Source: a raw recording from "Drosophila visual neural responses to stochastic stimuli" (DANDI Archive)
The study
The authors image neurons of the motion-detection circuit in the optic lobe of living fruit flies by two-photon microscopy while the flies view visual stimuli. They alter ion channel expression in single cell types to ask how the timing of excitatory and inhibitory inputs sets the speed tuning of motion detection.

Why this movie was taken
It is one recording of many, not chosen for what it shows. By its label (T4T5_GC6f_CT1) it is a genetic control, a female with the CT1 driver but no manipulation. T4 (light edges) and T5 (dark edges) neurons express GCaMP6f, brighter when calcium rises; excitation 930 nm. Left: fluorescence, fixed contrast. Right: dF/F against each pixel's 25th percentile in the clip, from -100% (black) to +495.3% (white), so no change is dark grey. It covers 0 to 59.69 s in 195 frames, about 0.31 s apart (4 raw frames averaged; 13 Hz assumed, though a header says 3 Hz), and only raw frames 1-780 of 12762. Stimulus content and times are not stored; scale unknown. Stripes or uniform flicker are probably stray stimulus light. Stored frames seem already motion-corrected: black margins and jumps can remain, and 79 shifted raw frames were moved back. No bleaching correction; orientation may be rotated or mirrored.

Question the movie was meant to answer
Does calcium in T4 and T5 neurons change during the session in this control fly, and if so, where and when?

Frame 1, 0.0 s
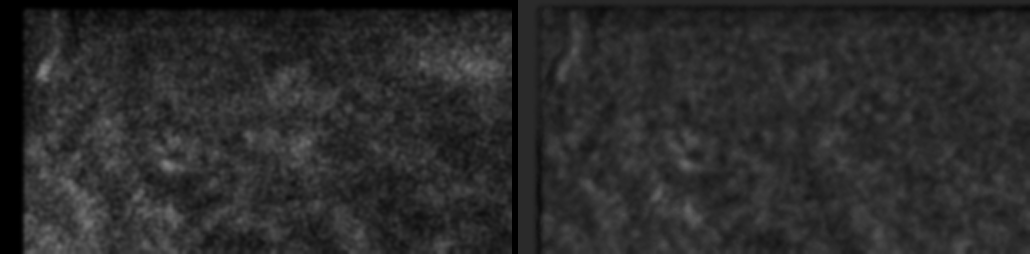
T4 and T5 neurons, the first direction-selective cells in the fly's motion pathway, are close to resting calcium here. GCaMP6f is dim across the neuropil, and most of the dF/F map sits near its no-change level. A few small patches and a thin strand at the tissue edge are slightly above baseline, which could be weak activity, but noise or residual movement could produce the same in a single frame.

From other work, each T4 dendrite in the medulla and each T5 dendrite in the lobula samples neighbouring points in visual space. Fast cholinergic inputs (glutamatergic inhibition too, for T4) combine with delayed GABAergic inhibition, part of it from CT1, a single wide-field cell whose terminals work almost independently in each column. The relative timing makes the dendrite depolarise for one direction of motion, and calcium then enters dendrites and axon terminals. The axons sort by preferred direction into four lobula plate layers.

The study alters channels in cells such as CT1 to shift that timing. This control carries the driver alone, so its CT1 inhibition should be normal. The brighter mottled patches are probably bundled T4/T5 processes, but I cannot assign layers or tell T4 from T5 here.

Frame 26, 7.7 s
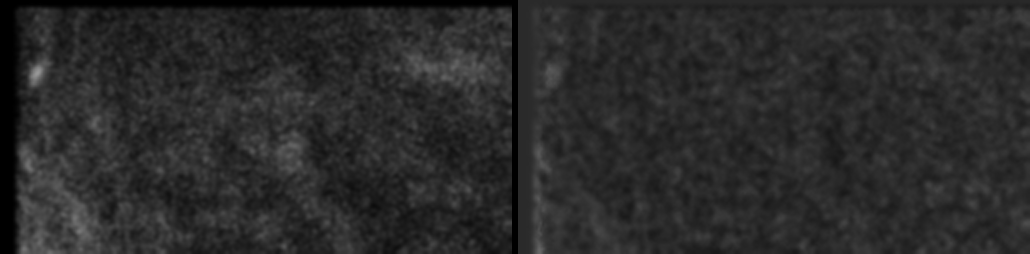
A far-edge patch of T4/T5 processes brightens briefly at the start, and otherwise these neurons stay near resting calcium over these 7.7 s. The patch's signal above its surroundings roughly doubles by 0.6 s and returns to its resting level by about 3 s. It keeps its place and outline, so a calcium transient is the best reading. The fast rise and slower fall suit GCaMP6f after a short burst of synaptic input. The trigger could be the onset of the display or a change in light level, since the background is also slightly higher in these frames, but the stimulus is not stored. Small bumps at the same moment in other control flies make a shared trigger likely.

The weak patches lower in the neuropil fade by about 1.2 s. The bright spot on the edge strand rises in dF/F around 5.2 to 6.5 s as it shifts sideways, so that change is better read as displacement.

The quiet that follows could mean no effective motion stimulus, or one outside the imaged cells' receptive fields. It says nothing yet about CT1 inhibition.

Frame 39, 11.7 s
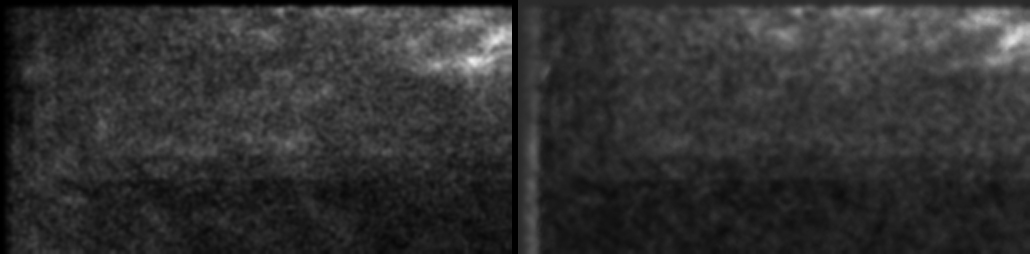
T4 and T5 neurons stay quiet until 11.1 s, then a response begins at the far edge. A corner of the far-edge neuropil rises in dF/F at 11.4 s and is intense by 11.7 s, with weaker brightening along the adjoining top border. The resting patches in mid-neuropil and at the far edge are still in their usual places, so the same section is being viewed and calcium entry is the likelier cause. Neighbouring processes lighting together within a few hundred milliseconds is what a stimulus reaching their shared part of visual space should produce.

From about 9 s the whole field also lightens evenly. Because the tissue's contrast is unchanged, this is probably stray stimulus light as the display brightens, rather than calcium rising in every neuron. It suggests that something bright is entering the fly's view, which would favour T4, the pathway for light edges, though T4 and T5 cannot be separated by position here.

The straight step to darker neuropil below is where shifted raw frames contribute nothing, and is not anatomical.

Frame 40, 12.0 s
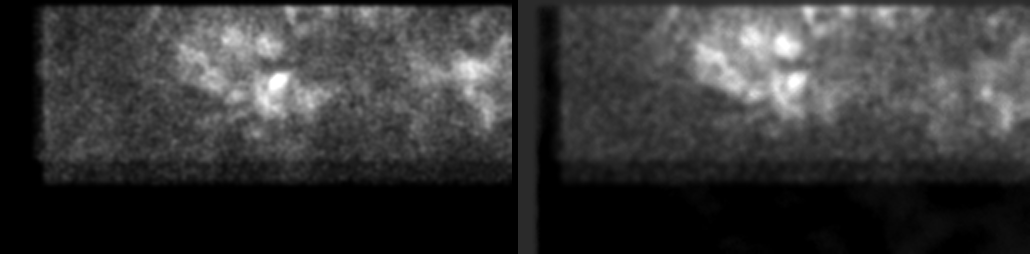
The T4/T5 response spreads from the far edge into the middle of the neuropil, where a cluster of processes now stands out that was barely visible 0.3 s ago. Several compact spots separated by dark gaps rise together in dF/F, the brightest to about +420%, as expected of separate terminals or dendrites in neighbouring columns.

The far-edge patch stays bright with an altered outline, so the activity is extending across the tissue rather than switching off in one place. The resting landmarks lie where they did before, within ordinary jitter, which argues against different tissue having been carried into the plane. In another control fly whose frames needed no such shifting, a bright band also appears at this point in the session, so a shared visual stimulus is the likely cause.

The wide empty margins are better explained by the image alignment than by a lurch of the brain: the stored frame was probably pulled toward the new bright processes and then moved back. With the field still lightening, a light edge exciting T4 is the simplest guess.

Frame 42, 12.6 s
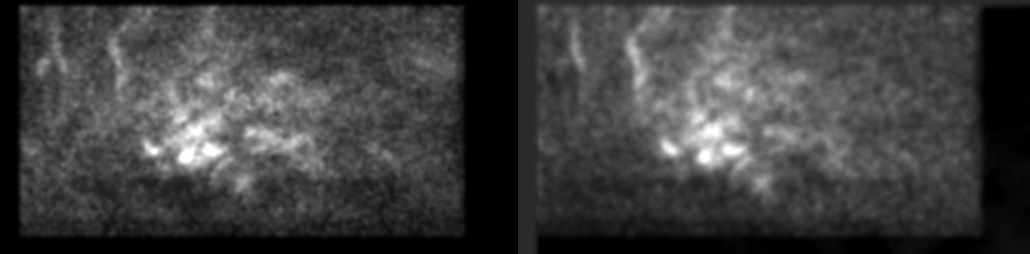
The active band of T4/T5 processes moves down through the neuropil, away from the top border. The compact spots of 12.0 s become a diffuse bright cluster at 12.3 s, and by 12.6 s a different set of small, sharp spots lies lower, while the far-edge patch has faded to near background. Each place lights and fades within a few frames as the next one lights, which is how a retinotopic array should respond to an edge sweeping across visual space. The resting mid-neuropil and edge structures stay roughly in place, so the changing pattern is probably a succession of active columns rather than one bundle sliding past.

Thin strands on the side opposite the far-edge patch sharpen as the band approaches. They are probably neurites of T4/T5 cells joining this activity, since axons and their terminals share calcium signals, though I cannot trace them to particular spots.

The empty margin changes sides as the bright region moves, which fits alignment following the activity. Small true movements of the brain may add blur, but they are not needed to explain the rise.

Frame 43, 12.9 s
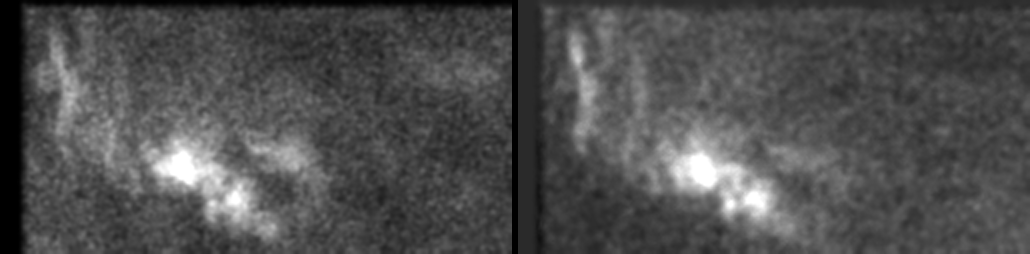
The T4/T5 response continues down the neuropil, and at 12.9 s its most active part is a large bright mass joined to a smaller knotted one in an oblique chain. The margins have almost closed and the dim far-edge and mid-neuropil patches are back in plain view at their usual places, while the chain itself is close to the top of the dF/F scale. Resting anatomy and intense activity are therefore visible in the same section, which is strong support for calcium entry over tissue displacement.

The chain lies lower than the cluster of 12.6 s, so the set of active columns is still changing. One edge strand now runs longer while its neighbour has faded, as would happen if the neurites feeding successive columns become active in turn.

The surrounding neuropil stays dim apart from the even background rise. The response is thus a narrow travelling band and not a tissue-wide one, as expected when each T4 or T5 cell sees only a small part of the visual field.

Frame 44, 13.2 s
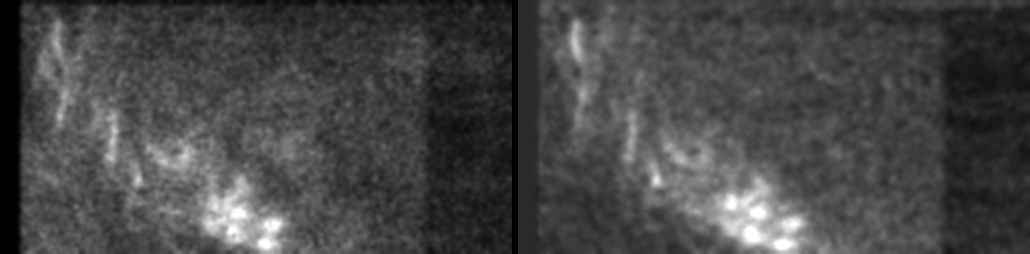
The active band reaches the lower part of the neuropil, where five or so rounded spots now shine, while the large mass of 12.9 s has faded within 0.3 s to a faint curved profile. A new group of T4/T5 columns has probably been excited just as the previous group falls, which matches an edge passing from one receptive field to the next. GCaMP6f's decay is quick enough to lose much of a short transient in this time.

The resting mid-neuropil patch stays in place, so the spots are unlikely to be the group of 12.6 s returning at the same depth; they also lie well below it. The compact shape suggests separate terminals or dendrites cut across.

The outermost strand keeps its place and its neighbour is now a row of short bright segments leading toward the cluster. These could be parts of active neurites that dip in and out of the plane on their way to it. The darker strip along the far side is where shifted raw frames contribute little, probably because alignment was again drawn toward the bright spots.

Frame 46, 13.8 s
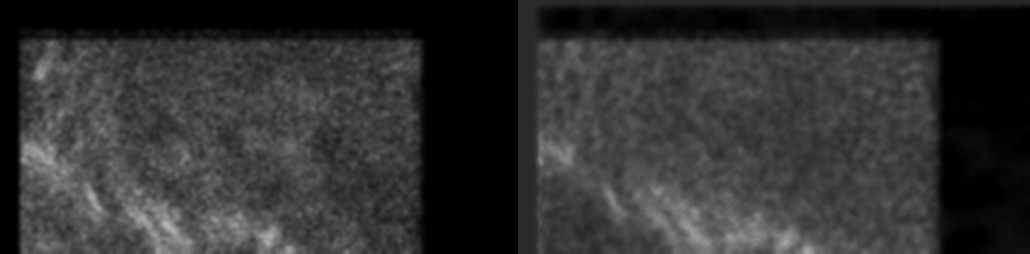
The T4/T5 response leaves through the lower border over these 0.6 s, completing its passage across the field. By 13.5 s the cluster has become a narrow chain with one intense spot beside the border, and by 13.8 s only dim oblique fibres remain. The resting mid-neuropil patch and edge strand keep their places throughout, so the fading is better read as activity moving on and GCaMP6f decaying than as processes leaving the plane. The remaining fibres are probably neurites of recently active cells cut lengthwise.

From the far edge and top border to the lower border, the band took about 2 s. A steady sweep of this kind is expected when a moving edge crosses a retinotopic sheet of direction-selective cells. Because the field lightened as it passed, a light edge driving T4 is the likeliest source, although the stimulus record is missing.

The empty margin now lies along the top, opposite to its position when the activity was high in the neuropil. That fits image alignment chasing the bright band and gives no reason to invoke a struggling fly.

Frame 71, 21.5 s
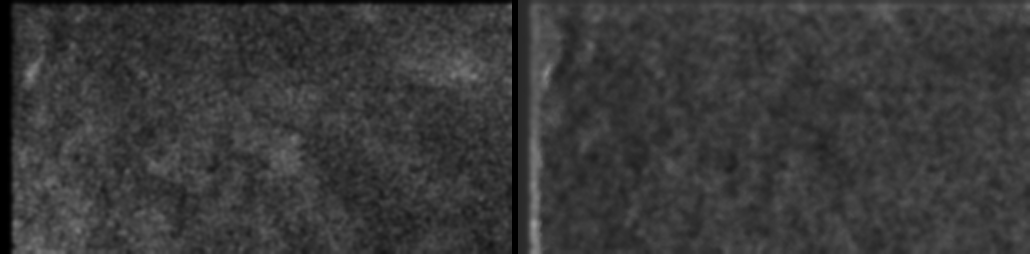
T4 and T5 neurons return to low calcium after the sweep and stay there through 21.5 s. The last oblique fibres fade by 14.8 s, as expected of decaying GCaMP6f after the active band has passed. The edge strand and the dim patches in mid-neuropil and at the far edge are unchanged in place and contrast, so they are resting anatomy such as denser processes or more indicator.

The whole dF/F map stays evenly raised, by about 45%, and begins to fall from about 20 s. The tissue's own contrast is the same as before 8 s, so this plateau is added light rather than sustained calcium, and it probably means the display remains bright. T4 and T5 respond to moving edges and much less to steady light, so quiet neurons under a bright field are not surprising.

One small spot at the top border stays somewhat bright from about 16 to 19 s. It could be prolonged activity in a single process or slight movement at the edge of the field, and it does not spread.

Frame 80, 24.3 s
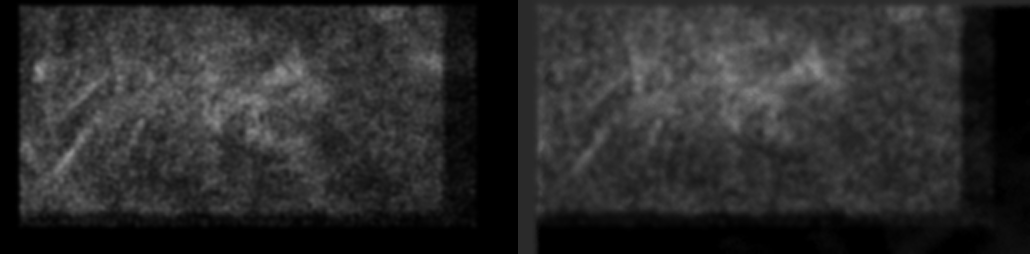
A second T4/T5 response begins at the top of the neuropil and moves into its middle. An oblique neurite beside the edge strand emerges at 22.8 s and is sharper by 23.4 s, a compact spot at the top border flares at 23.7 s, and a diffuse patch of mid-neuropil follows at 24.0 s. By 24.3 s this has become a knotted, branching mass with parallel oblique neurites near the edge strand. The edge strand and mid-neuropil patch stay in place, so these are probably successive columns and their neurites gaining calcium rather than a new section. The empty margins again lie on the side away from the activity, as expected if alignment is drawn toward it.

The order, top first, resembles the sweep at 11.7 to 13.8 s, but here the even background light is falling instead of rising. A dark edge crossing in the same direction would do this and would drive T5 instead of T4. That assignment is an inference from stray light.

The response is weaker and patchier than the first, which may reflect fewer T5 processes in this plane or a weaker stimulus.

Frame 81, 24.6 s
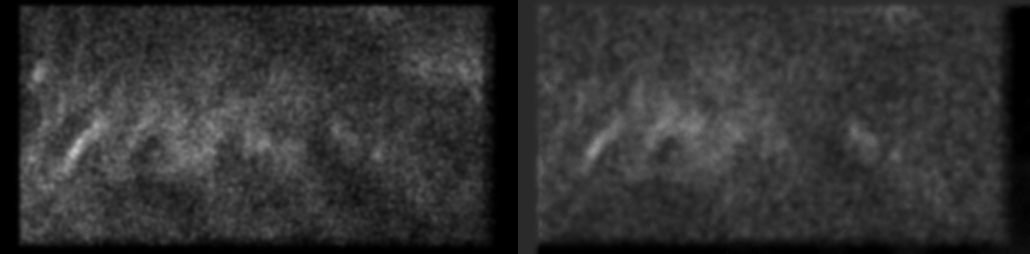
The second T4/T5 response moves further down the neuropil. The knotted mass of 24.3 s fades within 0.3 s while a diffuse band with a small arc rises lower and closer to the edge strand, and a compact spot appears beyond it toward the far edge. The edge strand and the far-edge and mid-neuropil patches all lie in their usual places at 24.6 s, so this is a shift of activity within nearly the same section. One group of columns falling as the next rises is what a moving edge should cause, and GCaMP6f is fast enough to show it.

The oblique neurite beside the edge strand is brighter, shorter and more curved than before. It may belong to cells now at the centre of the response, with a different stretch carrying calcium, although a small change of depth could add to its altered shape.

The far-edge patch is visible in raw fluorescence and barely raised in dF/F, as expected of resting processes not being driven at this moment.

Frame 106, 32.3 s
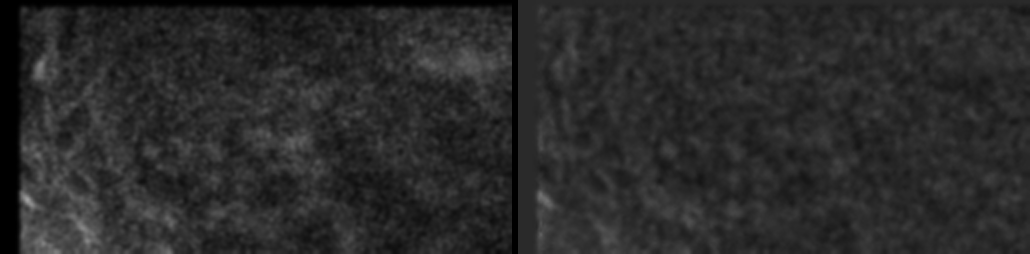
The second T4/T5 response peaks low in the neuropil and then leaves the field, after which the neurons stay near resting calcium through 32.3 s. A compact bright mass at 24.9 s, the strongest part of this response in mid-neuropil, moves lower at 25.2 s and reaches the lower border by 25.5 s. Only weak patches remain at 25.8 s. The sweep from top to lower border again takes about 2 s, in the same direction as the first, which supports a second edge passing over the same receptive fields. The background light reaches its low level at about the same time, consistent with a dark edge completing its crossing.

Around 25.8 to 26.8 s the resting landmarks sit slightly to one side, all by the same amount. That is a small shift of the whole image without change of section, and it does not alter the calcium reading.

At 32.3 s a short neurite and finer strands brighten at the near edge, low in the neuropil, with a small dF/F rise. Calcium entry into a few processes is possible, but a similar mesh was faintly visible at 28.3 s, so slight movement remains an alternative.

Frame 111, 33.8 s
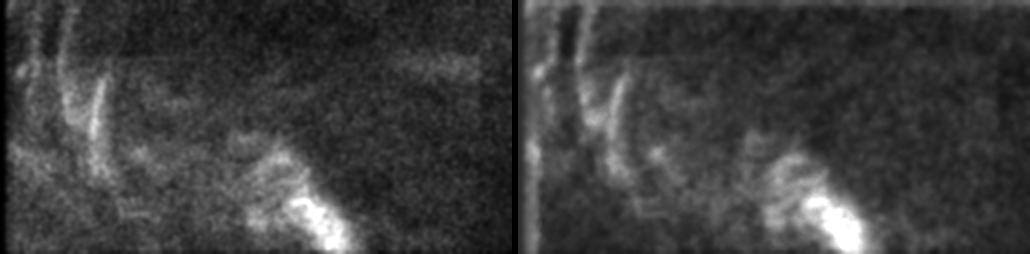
A third T4/T5 response enters from the lower border and advances into the neuropil. Fine neurites near the edge strand rise first, at 32.6 to 33.2 s, then a patch at the lower border at 33.2 s becomes a branched mass by 33.5 s. By 33.8 s it is a thick oblique trunk with finer looped fibres, close to the top of the dF/F scale. The margins have almost closed by then and the far-edge and mid-neuropil patches are visible with their usual form, so the rise is probably calcium entry in this section and not brighter tissue carried into it.

This band starts at the opposite border from the first two and lies farther from the edge strand. In other flies, opposite directions of motion activate separate layers of T4/T5 terminals (PMC5047565), so an edge now moving the other way could explain both differences, though I cannot assign a layer.

The background light is rising again, which favours a light edge and T4. The long curved neurites beside the edge strand probably belong to cells being driven now.

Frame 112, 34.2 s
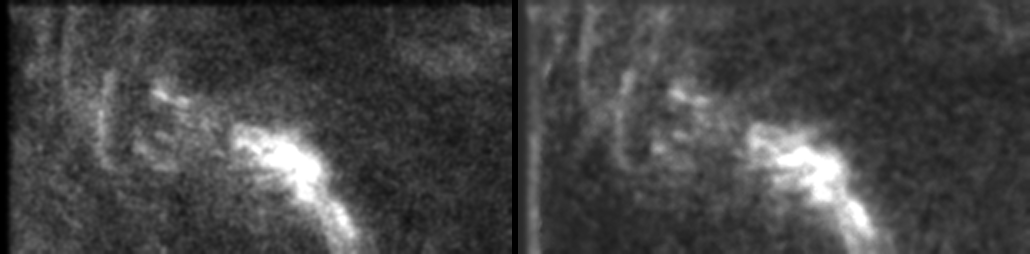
The third T4/T5 response advances away from the lower border. The trunk of 33.8 s now continues as a curved stalk into a broad, lobed mass deeper in the neuropil, where the looped fibres had been, and a small pair of spots rises beyond it toward the edge strand. The far-edge patch remains in its usual place and near baseline in dF/F, so this is a change in which processes carry calcium rather than a new section through the tissue.

Stalk and lobes could be an active axon bundle and the terminals or dendrites it serves, but this is a guess. The thinning at the border fits the trailing part of the response starting to decay while the leading part is still being driven.

Over the same interval the long curved neurites beside the edge strand fade. They were probably active slightly earlier, as different cells join and leave the moving band. The response is again local, and the neuropil on the far side stays quiet, as expected if the stimulus has not yet reached its receptive fields.

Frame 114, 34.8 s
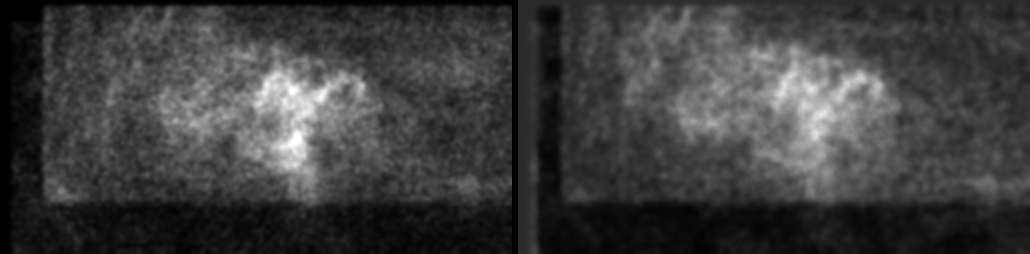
The third T4/T5 response keeps moving up the neuropil and broadens as it goes. At 34.5 s the lobed mass has narrowed to a forked core, its stalk toward the lower border has dimmed, and a faint arc surrounds it. By 34.8 s the core has given way to a branching fan over a short stalk, with a hazy glow reaching toward the edge strand. The far-edge patch keeps its position in both frames and the mid-neuropil patch in the second, so new columns are probably being recruited on the leading side while those behind fall silent.

The dimming stalk fits GCaMP6f decay after the stimulus has passed. The wider, fainter fan may be many processes driven together, some of them slightly out of focus, and activity in their fine branches would give the same haze.

The dark strip below the tissue at 34.8 s still holds faint signal, so this averaged frame mixes shifted and unshifted raw frames and may understate the peak. The far side is still comparatively quiet, so the response remains a travelling band and not a tissue-wide one.

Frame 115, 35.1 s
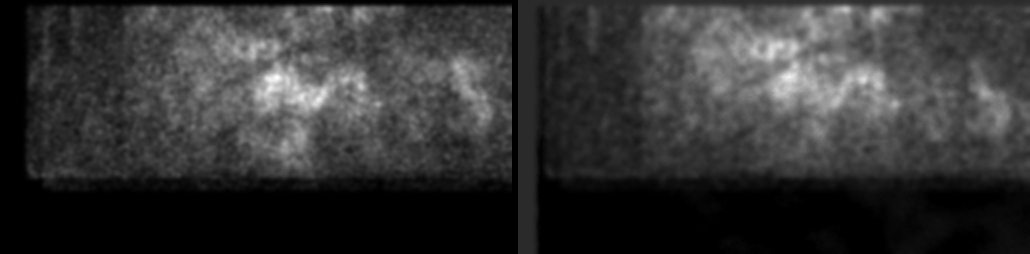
The third T4/T5 response has climbed into the upper neuropil and begins to reach the far side. The fan of 34.8 s becomes two irregular, knotted bands, its stalk fades to a diffuse remnant, and a short oblique structure rises at the far edge, which was quiet 0.3 s ago. The resting mid-neuropil patch has not moved, so activity is passing along the tissue while earlier columns decay. The far-edge rise fits the front of the band arriving in processes whose receptive fields lie next in the stimulus path.

The empty margin lies beneath the tissue now that activity is high in the neuropil, as it did at 12.0 s. That association supports alignment being pulled by the bright band, and the straight step to dimmer neuropil on the edge-strand side is where fewer raw frames contribute.

The rearranged outline could include a little real movement. The steady advance from lower border to top, however, is easier to explain by a stimulus crossing a retinotopic array than by the brain drifting through several depths.

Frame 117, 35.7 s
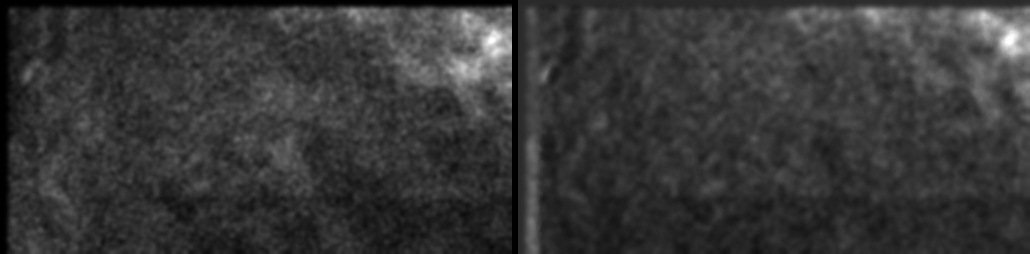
The third T4/T5 response passes out of mid-neuropil and ends at the far edge and top border. At 35.4 s the knotted bands have dimmed to a faint arc in place, as GCaMP6f decay would produce, while a sharp curved process lights between the top border and the far edge. By 35.7 s that region is a compact bright cluster in the far corner and mid-neuropil is back near rest. The edge strand's spot and the resting patches are in place, so local calcium entry is the best reading of the corner's strong dF/F rise.

This corner was the first place to respond at 11.4 to 11.7 s and is now the last. The same processes lying at the start of one sweep and the end of the other is what reversal of an edge's direction would produce. The band took a little over 2 s to cross from the lower border, similar to the earlier sweeps.

The faint straight step to darker neuropil comes from mixed raw frames and has no biological meaning.

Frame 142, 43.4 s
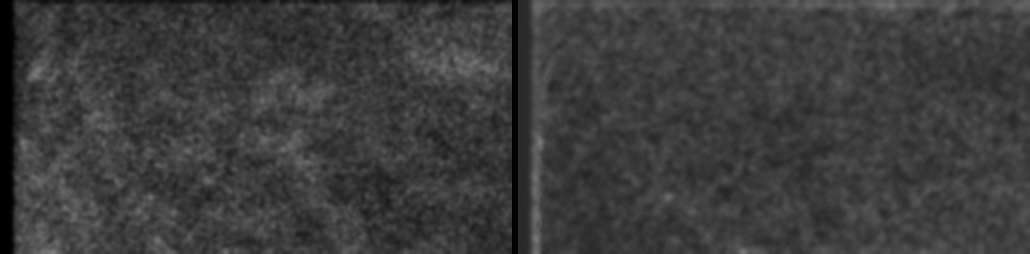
T4 and T5 neurons return to low calcium after the third sweep and stay there through 43.4 s. The far-corner cluster decays in place, from about +465% at 35.7 s to roughly +260% at 36.0 s and +110% by 36.9 s relative to surrounding tissue. With the edge strand and resting patches steady, this falling tail looks like GCaMP6f after a calcium transient rather than a process slipping out of focus. Its brevity also fits a moving stimulus that has passed.

The whole map lightens evenly until about 38 s and then holds. As on the earlier plateau, the resting patches keep their contrast above their surroundings, so added stimulus light explains this better than calcium in every neuron. The T4/T5 cells are therefore quiet under a probably steady bright display, as motion detectors should be.

The edge strand's small dF/F changes around 39.4 and 42.2 s and faint spots near the lower border at 43.4 s are no larger than earlier flicker.

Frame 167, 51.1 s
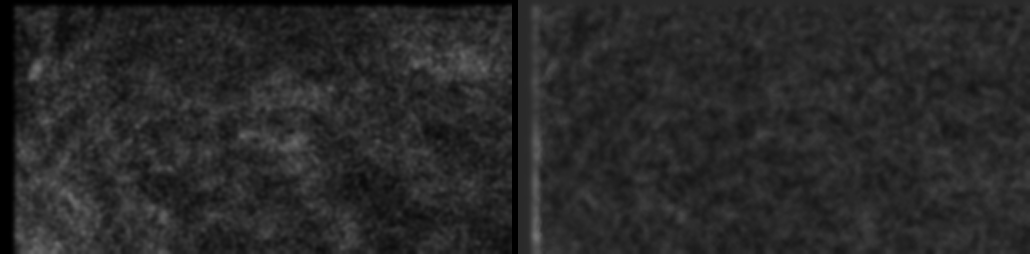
A fourth T4/T5 response crosses the neuropil from the lower border to the far edge, then the neurons return to rest. A forked pair of neurites low beside the edge strand and a patch at the lower border rise by 45.8 s. A bright core fills mid-neuropil at 46.5 s and splits into two compact spots at 46.8 s. Fainter activity and long oblique neurites appear higher at 47.1 s, and the far edge is intense at 47.4 to 47.7 s. Margins stay closed and the resting patches stay in place until about 46.8 s, so the core is clear evidence of calcium entry without displacement. A small uniform shift comes only at 47.1 to 47.4 s.

The direction matches the third sweep. The background light falls evenly from about 47 to 50.5 s, so a dark edge and T5 are likely, although this fall starts only as the response is ending. An edge could excite these receptive fields before it darkens much of the display.

All local activity is gone by 48.6 s. The even dF/F decline by 51.1 s is loss of stray light, not calcium leaving every neuron.

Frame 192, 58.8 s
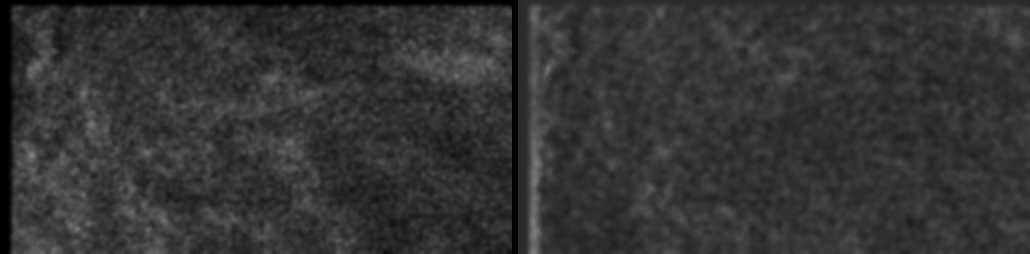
T4 and T5 neurons stay near resting calcium through 56.3 s, then a few neurites near the edge strand brighten briefly. The mid-neuropil and far-edge patches remain visible in raw GCaMP6f but nearly flat in dF/F, as expected of resting anatomy.

From 56.9 s a branched oblique process rises modestly, its brightest part moving lower in the neuropil by 57.8 s, and only a faint remnant is left by 58.8 s. The resting landmarks keep their places and form over these frames, so weak calcium entry into one or a few neurites is likelier than drift in depth. Similar neurites beside the edge strand brightened shortly before the sweeps at 23.7 and 33.2 s, so these could be cells whose receptive fields are reached early, but that is a guess.

The whole dF/F map begins to lighten evenly from about 57 s. This repeats the earlier slow rises, so it probably marks the display brightening again, and bleaching cannot explain it. No sweep has crossed the neuropil by 58.8 s.

